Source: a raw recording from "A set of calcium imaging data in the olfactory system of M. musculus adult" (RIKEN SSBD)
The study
In vivo two-photon GCaMP imaging of sensory neurons, their axon terminals in glomeruli, and mitral/tufted cells, comparing activity during nasal airflow (natural breathing, artificial sniffing or continuous flow) and during odors at several dilutions.

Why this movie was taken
It is one of many recordings in the collection, made as a narrow, fast-scanned strip to follow single sniff cycles. A living, tracheotomized adult mouse expresses GCaMP3 (brighter when calcium rises) in mitral/tufted cells; that these are dendrites in glomeruli is inferred. Odor: valeraldehyde 1:100 for 12 s (name and dilution inferred from a file label); artificial sniffing, one cycle per 0.6 s (inferred). Onset at about 55 s is inferred from signal timing in sampled trials, not recorded. Both panels show the same 457 x 16 µm strip, 0.66 µm per displayed pixel. Top, gray: lightly smoothed fluorescence. Bottom: dF/F against the 48-53 s mean, 4 µm blur: black no change, red +30%, yellow +80%, white +150% or more, blue -25%, cyan -50%. 249 frames, 0.112 s apart, each the mean of 4 scans, cover 48.0-75.8 s of an 81 s recording. Detector offset, motion and bleaching are uncorrected, and no breathing trace is supplied.

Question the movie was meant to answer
Does fluorescence in this strip change around odor exposure or with the sniff cycle and, if so, where, when and in which direction?

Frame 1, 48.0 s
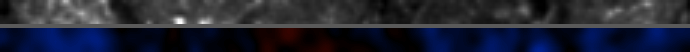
Mitral and tufted cells are the output neurons of the olfactory bulb. Each sends an apical dendrite into a glomerulus, where axons of sensory neurons sharing one odorant receptor release glutamate onto it, while periglomerular and other local interneurons shape and inhibit that input. Calcium enters active dendrites and brightens GCaMP3, so the signal reports both excitation and, if resting activity is high enough, its suppression. Airflow alone can drive this circuit, since many sensory neurons are known to respond to mechanical pressure as well as odor. Here the tracheotomy separates nasal airflow from breathing, and the experiment asks how valeraldehyde alters activity already paced by artificial sniffs about every 0.6 s.

The cells are now in their pre-odor state. GCaMP3-rich, finely textured neuropil, probably glomerular dendrites, is broken by dark gaps that may be vessels or unlabelled cells; two compact bright spots could be cell bodies or thick processes. Calcium signal is slightly below its baseline mean in the brightest neuropil at one end and in patches across the opposite half, while a small intervening region is slightly above it. This may be a trough of sniff-locked activity in some glomeruli, but a single frame cannot exclude spontaneous fluctuation, tissue motion or noise.

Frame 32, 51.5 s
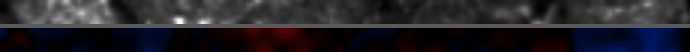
Airflow alone is already pacing the mitral/tufted dendrites. In the brightly labelled neuropil at one end, calcium rises and falls about once per artificial sniff, by roughly 10% to either side of its mean, with highs near 48.3, 48.9, 49.5, 50.1, 50.7 and 51.2 s. Each sniff probably makes pressure-sensitive sensory axons release a bout of glutamate, and calcium drains in the pause that follows. The neuropil at the opposite end keeps the same beat; its dips at 50.4 and 51.0 s are separate troughs with a recovery between them. The intervening neuropil ripples by only about 3-5% and tends to crest later, by up to 0.1 s. Separate glomeruli therefore share a rhythm but differ in strength and phase, as expected if their receptors and local inhibition handle airflow differently.

Nothing changes lastingly. Broad patches brighten and dim while their texture stays in place, and they do not all crest together, so sideways tissue movement explains little of the rhythm, although movement in depth cannot be excluded. Small changes along sharp edges, beside a compact bright structure and a thin process, are likelier to be movement.

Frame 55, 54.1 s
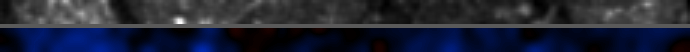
The mitral/tufted dendrites keep following every airflow cycle, still before the inferred odor onset. The brightly labelled end crests at about 51.9, 52.5, 53.1 and 53.7 s, at +7 to +10%, and empties to about -10 to -13% between. The far end crests with it or slightly sooner. Four regular cycles at about 0.6 s make sniff-paced sensory input much likelier than spontaneous activity or drift.

The neuropil beside the oblique process and the darker neuropil farther along ripple less, mostly by 3-5%, and crest roughly 0.1 s after the far end, for example at 52.6 s when the far end is already falling. Weaker airflow drive, later sensory input or brief inhibition could each cause that delay. Because glomeruli crest in sequence and no sideways displacement of matching size accompanies the swings, movement is unlikely to produce them.

The broad dip at 54.1 s is another trough of the same cycle, not odor-evoked inhibition. The compact structure that fades at the strip's edge then may simply be shifting a little across that edge.

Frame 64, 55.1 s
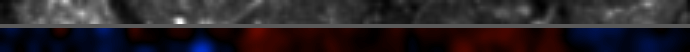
The mitral/tufted dendrites complete two more airflow cycles without a clear odor response. The two ends remain the strongest sniff reporters: the brightly labelled end crests near +9% at 54.3 and 54.8 s and drops to about -12% between, while the far end crests at the same times at +5 to +8%. By 55.1 s both are falling again, as their usual phase predicts.

The neuropil beside the oblique process crests later, at 54.4-54.5 s and again at 54.9 s, and is still about +5% at 55.1 s while the ends sink. The darker neuropil farther along also crests late, reaching about +8% at 54.9 s. Staying elevated while the ends fall therefore reflects their usual lag of roughly 0.1 s, probably set by later sensory input or brief inhibition, rather than a different kind of drive.

The rise in the darker neuropil is within its earlier airflow swings and already slips slightly by 55.1 s, so it need not be odor. A compact structure at the strip's edge also dims at times, which may include slight movement.

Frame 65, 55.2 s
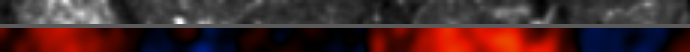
The mitral/tufted dendrites of the darker neuropil farther along and of the brightly labelled end are probably starting their odor response together. Within one 0.11 s step, calcium in the darker neuropil jumps from about +5% to +20-40% across roughly 85-100 µm, enough for one or two glomeruli, and its fine processes brighten too. Probably many sensory axons carrying a valeraldehyde-sensitive receptor release glutamate together as odorized air arrives, with external tufted cells and dendrodendritic coupling amplifying the volley.

The brightly labelled end climbs from just below baseline to about +20% in the same step. That exceeds its earlier highs of about +13%, and it comes when its airflow cycle should be near a trough, so this is more than another airflow crest.

The adjoining far-end neuropil stays slightly below baseline across a fairly sharp border, as expected of separate glomerular inputs and hard to explain by movement. The neuropil beside the oblique process returns to about baseline on its usual cycle. Persistence over coming sniffs must separate odor from a strong airflow response.

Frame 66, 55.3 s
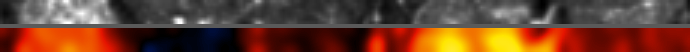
The mitral/tufted dendrites in the darker neuropil are deepening what is now very probably an odor response. Their calcium signal climbs from about +30% to +50-85% in one step, well above any earlier swing, and peaks in two neighbouring patches that could be two glomeruli or two dendritic tufts in one. GCaMP3 lags calcium, so part of this climb probably reports entry that began by the previous frame, with continuing glutamate release and recurrent excitation adding to it.

The brightly labelled end more than doubles its rise, to about +45%, far beyond its airflow range, so it belongs to the first glomeruli recruited. Its smaller percentage need not mean weaker drive, because its resting fluorescence is higher and the detector offset dilutes the percentages unequally. The neuropil beside the oblique process rises only to about +8%, and that around the compact bright structures stays near or just below baseline, so recruitment is selective and staggered.

The far-end neuropil turns from slightly below baseline to about +15%: it may respond later and more weakly, or be rising with its sniff cycle.

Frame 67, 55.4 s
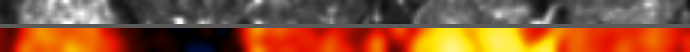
The odor response is now recruiting more glomerular neuropil, in sequence. The mitral/tufted dendrites beside the oblique process, barely above baseline one step ago, jump to about +30-50%, and the far-end neuropil climbs to about +30-40%. Both brighten over broad areas while their processes hold position, so calcium entry explains this better than movement, and the far end is probably responding rather than merely rebounding. These glomeruli lag the darker neuropil by roughly 0.1-0.2 s within the same sniff, probably because their receptors bind valeraldehyde less strongly or their sensory axons fire later; inhibition delaying the output cells, or spread through local circuits, could also contribute.

The darker neuropil still leads, at about +80-100% as its two peaks broaden, but its climb is slowing. The brightly labelled end gains only a little, to about +50%. Neuropil around the compact structures stays near baseline, so recruitment is wider than I judged but still selective.

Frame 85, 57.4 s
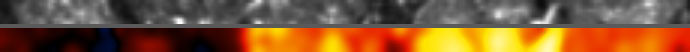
The glomeruli are now diverging into sustained and transient odor responses, both strongly paced by sniffs. Calcium in mitral/tufted dendrites of the leading neuropil swings between about +75 and +110%, cresting at 56.0, 56.6 and 57.2 s. The far end and the neuropil beside the oblique process reach about +50-60% and fall to about +30-35% between sniffs, so each sniff probably renews glutamate release after much of the last response has decayed. The far end now crests slightly after the leading neuropil, although under airflow alone it came first. Odor has therefore changed the order of firing as well as its strength, probably because receptors differ in how quickly odor drives them.

The brightly labelled end keeps the beat, cresting about 0.1 s ahead of the leading neuropil, but each sniff soon adds less. It reaches its highest, about +55%, on the second sniff at 56.0 s, then crests near +42% and +25% and falls to baseline by 57.4 s. Its texture stays in place, so movement explains this poorly. Its sensory axons may be adapting, or periglomerular and lateral inhibition may be curtailing the response.

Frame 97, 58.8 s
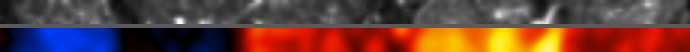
The mitral/tufted dendrites in the brightly labelled end are moving from a spent odor response into suppression, one sniff at a time. Their calcium signal still crests with each sniff, but lower each time, at about +10% at 57.7 s and -2% at 58.3 s, and its troughs deepen from about -5% at 57.5 s to -16% at 58.1 s and -21% by 58.8 s. The neuropil keeps its texture as it dims, and the loss largely stops at the dark gap beside it. One glomerulus is probably losing calcium that airflow had sustained before odor, so its response is biphasic. Sensory adaptation could do this, as could periglomerular inhibition of its dendrites or axon terminals.

The other responding glomeruli stay excited and sniff-paced. The leading neuropil crests near +95% at 57.8 and 58.4 s and falls to about +75% at 58.1 s and +65% at 58.8 s, so its level is beginning to wane. Both glomeruli are low at 58.1 and 58.8 s because both follow the sniff, but the falling crests show that the suppression is more than a shared trough.

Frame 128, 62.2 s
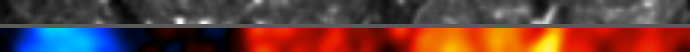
The glomerulus at the brightly labelled end settles into lasting suppression and stops following the sniff. Calcium in its mitral/tufted dendrites falls from about -20% to -40%, deepest in the centre of a patch some 50 µm wide, and its sniff-locked swing shrinks from about 8% to either side to 2% or less. The neuropil across the dark gap stays near baseline, so bleaching or a strip-wide focus shift is unlikely. Losing both level and rhythm fits sensory drive that has nearly stopped better than tonic inhibition laid over an intact input. In other work, suppressed calcium in mitral/tufted cells was nearly always accompanied by reduced glutamate input [PMC8059884]. Presynaptic inhibition of the sensory terminals could also withhold that input, and a signal near its fluorescence floor would hide small swings.

The excited glomeruli wane while keeping strong ripples. The leading neuropil's crests fall from about +88% to +73%, the far end's from about +43% to +35%, and those beside the oblique process also drop, whereas the process beside the dark gap fades less. Receptor adaptation is a likely cause.

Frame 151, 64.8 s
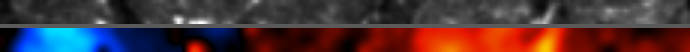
The excited glomeruli keep answering every sniff, with only a slow loss of calcium, although odor is probably still present. In mitral/tufted dendrites of the leading neuropil, successive crests slip from about +67% at 62.7 s to +60% at 64.4-64.5 s and troughs from about +41% to +33%. The neuropil beside the oblique process declines a little more, from crests near +30% to about +24%, while the far end holds crests near +30-35% and troughs near +12%. Receptor adaptation or presynaptic inhibition that differs slightly between glomeruli could explain this.

The low state at 64.8 s, with the leading neuropil near +35% and the other excited regions near +10%, is an ordinary trough, about as deep as those of the preceding sniffs. The compact structure stretching along the strip's edge has been changing gradually, with a local increase beside it, so some tissue is slowly shifting there without setting the sniff rhythm.

The suppressed glomerulus stays near -40 to -45% through all these sniffs, suggesting its drive remains withheld. Neuropil across the dark gap sits a few percent low, which could be weak inhibition, drift or bleaching.

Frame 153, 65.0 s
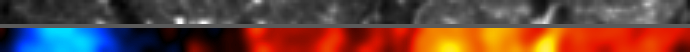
A new sniff is probably renewing excitation in the odor-responsive glomeruli. Calcium in the mitral/tufted dendrites of the leading neuropil climbs from about +37% to +60% by 65.0 s, and most of that rise is present by 64.9 s. The far end rises from about +11% to +34%, half of it in each step. The neuropil beside the oblique process barely changes in the first step, then jumps to about +24%. The glomeruli therefore answer in the same order as at odor onset, with the neuropil beside the oblique process trailing the leading neuropil by roughly 0.1 s and the far end in between. Later sensory input or brief inhibition holding the output cells back would fit.

The rebound restores the crest of the preceding sniff without sideways displacement of the neuropil, so movement adds little to it, and movement would not readily produce this staggered order.

The suppressed glomerulus stays near -40 to -45%, so whatever withholds its drive persists through this sniff.

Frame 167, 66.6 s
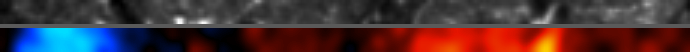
The odor-excited glomeruli hold a nearly steady, sniff-paced response late in the odor period. In mitral/tufted dendrites of the leading neuropil, crests pass from about +60% at 65.0 s to +55% at 65.6 and 66.2 s, while the troughs at 65.4, 65.9 and 66.6 s all lie near +30%. The low at 66.6 s is therefore an ordinary trough rather than a further loss. Only the neuropil beside the oblique process sinks a little deeper, from about +13% to +8% in its troughs, so any remaining receptor adaptation or presynaptic inhibition is slow.

The leading neuropil crests at 65.0 and 65.6 s and is falling by 65.1 and 65.7 s, when the neuropil beside the oblique process reaches its high. Its lag of roughly 0.1 s is thus repeated, so later sensory drive or brief inhibition seems built into its cycle. The process beside the leading neuropil's dark gap still reaches about +70%, so its calcium stays above its neighbours'.

The suppressed glomerulus stays near -40 to -45% with almost no ripple, so airflow still does not visibly drive it.

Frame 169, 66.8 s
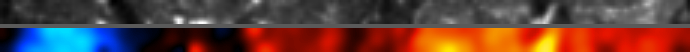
The odor-responsive glomeruli are probably answering another sniff, three cycles after the 65.0 s crest. In the leading neuropil, calcium in the mitral/tufted dendrites rises from about +30% to +48% by 66.7 s and then nearly levels off at about +53%, as expected of a brief, synchronous volley of glutamate from sensory axons. The neuropil beside the oblique process barely moves in that step, then reaches about +20% by 66.8 s. The far end climbs across both steps from about +11% to +30%. The same order as in the preceding sniffs returns, with later sensory input or brief inhibition the likeliest reasons. Processes largely hold position, so movement adds little.

The crest matches those of the two preceding sniffs, so the sensory drive is only modestly adapted after some 11 s of odor.

The suppressed glomerulus stays near -40 to -45%, so this sniff does not restore its calcium either.

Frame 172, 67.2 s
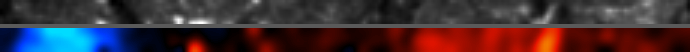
The odor-excited glomeruli are shedding calcium after the last sniff's volley, as sensory glutamate release pauses. In the mitral/tufted dendrites of the leading neuropil, the signal slips slightly by 66.9 s, then falls from about +53% at its crest to +22% by 67.2 s. The neuropil beside the oblique process and the far end hold until 66.9 s before dropping to roughly +5-10%, so their lag also appears in the decline. The process beside the dark gap remains highest, near +45%, but is fading too.

The fall steepens smoothly over several steps while the neuropil holds its place, so calcium clearance and GCaMP3 unbinding can explain it without tissue movement. Its level is already below the troughs of about +30% reached in the preceding sniffs. Odor may be clearing, since its inferred end is about 67 s, but a late sniff or sudden adaptation would look similar; the next sniff must decide.

The suppressed glomerulus stays near -40 to -45%, so its drive has not yet returned.

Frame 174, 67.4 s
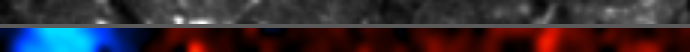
The odor drive to the excited glomeruli has probably stopped. At this point in the cycle, mitral/tufted dendrites of the leading neuropil should be climbing again, as they did one sniff earlier at 66.7-66.8 s. Instead their calcium signal keeps falling, from about +22% to +14% at 67.3 s and +8% by 67.4 s. A volley missing this abruptly fits odor leaving the nose near its inferred 67 s end better than gradual adaptation, although a delayed sniff could look the same. With little new glutamate, calcium extrusion and GCaMP3 unbinding can now dominate.

The process beside the dark gap fades more slowly, to about +25-30%, perhaps because a thicker process clears calcium less quickly. The far end and the neuropil around the compact structures stay only a few percent above baseline; the brighter spot beside one compact structure has built up slowly and is probably a shift of tissue at the strip's edge.

The suppressed glomerulus stays near -40 to -45%, so its suppression outlasts most of its neighbours' excitation, at least briefly.

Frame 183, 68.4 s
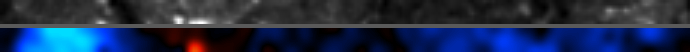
The glomeruli have now passed from odor drive back to airflow alone, and the leading neuropil goes through baseline into a post-odor undershoot. More than a full sniff cycle passes without another volley there, so a merely delayed sniff is unlikely. Calcium in its mitral/tufted dendrites falls from about +8% to slightly below baseline by 67.7 s, then sinks more slowly to about -15% by 68.4 s, deepest in patches. The process beside the dark gap also loses its lead, so its slower decay only postponed the return.

Sniffing itself continues: the far end dips to about -8% at 67.7 s, recovers to -2% at 68.0 s and dips again by 68.4 s, and the neuropil around the compact structures ripples with it a few percent above baseline. The leading neuropil shows no such ripple, so it has lost its airflow response as well as its odor response. Adapted sensory terminals or lingering presynaptic inhibition would do that, and uniform bleaching would not.

The suppressed glomerulus remains near -40 to -45%, showing no rebound.

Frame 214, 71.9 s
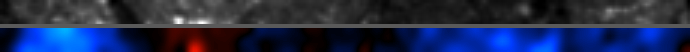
The suppressed glomerulus is starting to follow airflow again, about 3 s after the inferred odor end. Calcium in its mitral/tufted dendrites stays near -41% (centre about -46%) until 69.6 s. Small crests then return with each sniff and grow, reaching about -37% at 69.7 s, -34% at 70.3 s, -27% at 71.0 s and -22% at 71.5 s, while the troughs lift to about -31% by 71.9 s. Level and rhythm come back together, as expected if sensory drive is returning while its axons recover from adaptation or presynaptic inhibition; a slow focus shift would not grow in steps of one sniff.

The leading neuropil does not recover: its undershoot holds near -18%, deeper in small patches, with almost no ripple. The far end meanwhile swings between about -15% and baseline, and the neuropil around the compact structures crests near +8 to +14% at 68.7 and 69.3 s, so airflow still reaches other glomeruli. Uniform bleaching is therefore unlikely, and the two losses recover independently.

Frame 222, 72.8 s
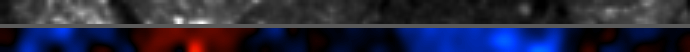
The suppressed glomerulus continues its stepwise recovery. Calcium in its mitral/tufted dendrites rises from about -31% in the 71.9 s trough to -17% at 72.2 s, slips back to -28% at 72.5 s, then climbs to about -10% by 72.8 s, with some processes near baseline. Each crest stands higher than the last and the swing between them is again close to 10% to either side, so sniff-driven glutamate release is probably regaining its former strength. Inhibition of its dendrites or sensory terminals may be waning, or its receptors recovering from adaptation.

The far end follows the same rhythm, from about -13% to near baseline, and the neuropil around the compact structures also crests at 72.8 s. The leading neuropil stays near -18%, deeper in patches, with almost no ripple. Neighbouring tissue oscillating while it stays flat argues against a strip-wide shift and suggests that its airflow drive is still adapted or inhibited.

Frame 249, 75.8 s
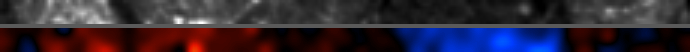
The suppressed glomerulus has nearly regained its airflow-driven calcium by about 9 s after the inferred odor end. Its mitral/tufted dendrites crest higher with each sniff, at about -5% at 73.3 s, +1% at 74.0 s, +3% at 74.6 s, +6% at 75.2 s and +9% at 75.8 s, and their troughs lift from about -23% to -13%. The swing is again about 9% to either side, almost as large as before odor. The last high is therefore a sniff crest rather than rebound excitation. The same processes brighten in place, consistent with sensory terminals recovering from adaptation or inhibition waning.

The far end keeps its own ripple but stays lower than before odor on average, near -7%, touching baseline only at crests. The leading neuropil stays near -18% with less than 1% ripple, although airflow moved it by 4-5% before odor. Bleaching or local focus drift could lower its level, but would not readily remove the rhythm, so adapted sensory input or lasting presynaptic inhibition is likelier. The strongest odor response thus leaves the longest silence.

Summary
Mitral/tufted dendrites collect glutamate from sensory axons in glomeruli, while local interneurons restrain them. Airflow and odor arrive together with each sniff, so calcium reflects both drives and their inhibition.

Before about 55 s, dendritic calcium follows every 0.60 s sniff, by about 10% to either side in the brightly labelled end, 7% at the far end and 3-5% elsewhere. At 55.2 s the leading neuropil and the brightly labelled end are excited together, and their neighbours follow within about 0.1-0.15 s. The leading neuropil reaches about +110% at 56 s, then wanes to crests near +55% while keeping a strong sniff ripple, probably through adaptation.

The brightly labelled end reaches about +55%, weakens sniff by sniff from the third sniff, returns to baseline by 57.4 s, and sinks to about -41%, losing its ripple. Since dimming requires prior calcium, airflow or spontaneous activity probably sustained it before odor.

Excitation decays at 67.0-67.5 s, when the next odor volley fails to come. The leading neuropil undershoots to about -18% and no longer follows sniffs, whereas the suppressed glomerulus recovers from 69.7 s, one growing crest per sniff, to near baseline.

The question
The movie answers yes to both parts. Around the inferred odor period fluorescence changes in a place-dependent direction: the leading neuropil, the neuropil beside the oblique process and the far end rise and stay raised; the brightly labelled end rises briefly, then falls far below baseline. Three repeat recordings show the same sequence, so it is not an accident of one trial.

Sniff-cycle modulation is present before, during and after odor, and odor changes its timing. Measured against the steady 0.60 s rhythm, the leading neuropil crests about 0.1 s earlier during odor, the brightly labelled end also about 0.1 s earlier, and the far end about 0.05 s later, in all four recordings. Sideways movement at this rhythm is too small to explain it, though movement in depth is unmeasured. Without a breathing trace, phase relative to inhalation is unknown, and the unsubtracted detector offset makes the percentages underestimates, most of all in dark neuropil.

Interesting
1. One glomerulus switches from excitation to suppression within about 3 s and loses its sniff ripple until almost 3 s after the inferred odor end. Losing level and rhythm together suggests failing sensory drive, in line with work finding reduced glutamate input in nearly all suppressed mitral/tufted responses [PMC8059884]; presynaptic or periglomerular inhibition remains possible. I am confident of the sequence, less of the mechanism. Imaging its sensory terminals and dendrites together, with GABA receptors blocked locally, would separate these.

2. The most excited neuropil stays below baseline without ripple more than 8 s after its excitation ends, while other glomeruli follow airflow again. Its resting brightness is back at the start of the next two recordings, which argues against lasting bleaching. Strong odor drive probably leaves airflow input adapted or presynaptically inhibited. Longer trials, several dilutions and GABA-B block would test it.

3. Odor reorders the glomeruli within the sniff. Under airflow alone the far end crests about 0.1 s before the leading neuropil; with odor it crests slightly after it, and the neuropil beside the oblique process lags by about 0.1 s. Receptor-specific odor latency or brief inhibition could set this. Confidence in the shift is high because it repeats, but the mechanism is open. Faster imaging with recorded airflow, across odors and concentrations, would test whether such timing identifies the odor.

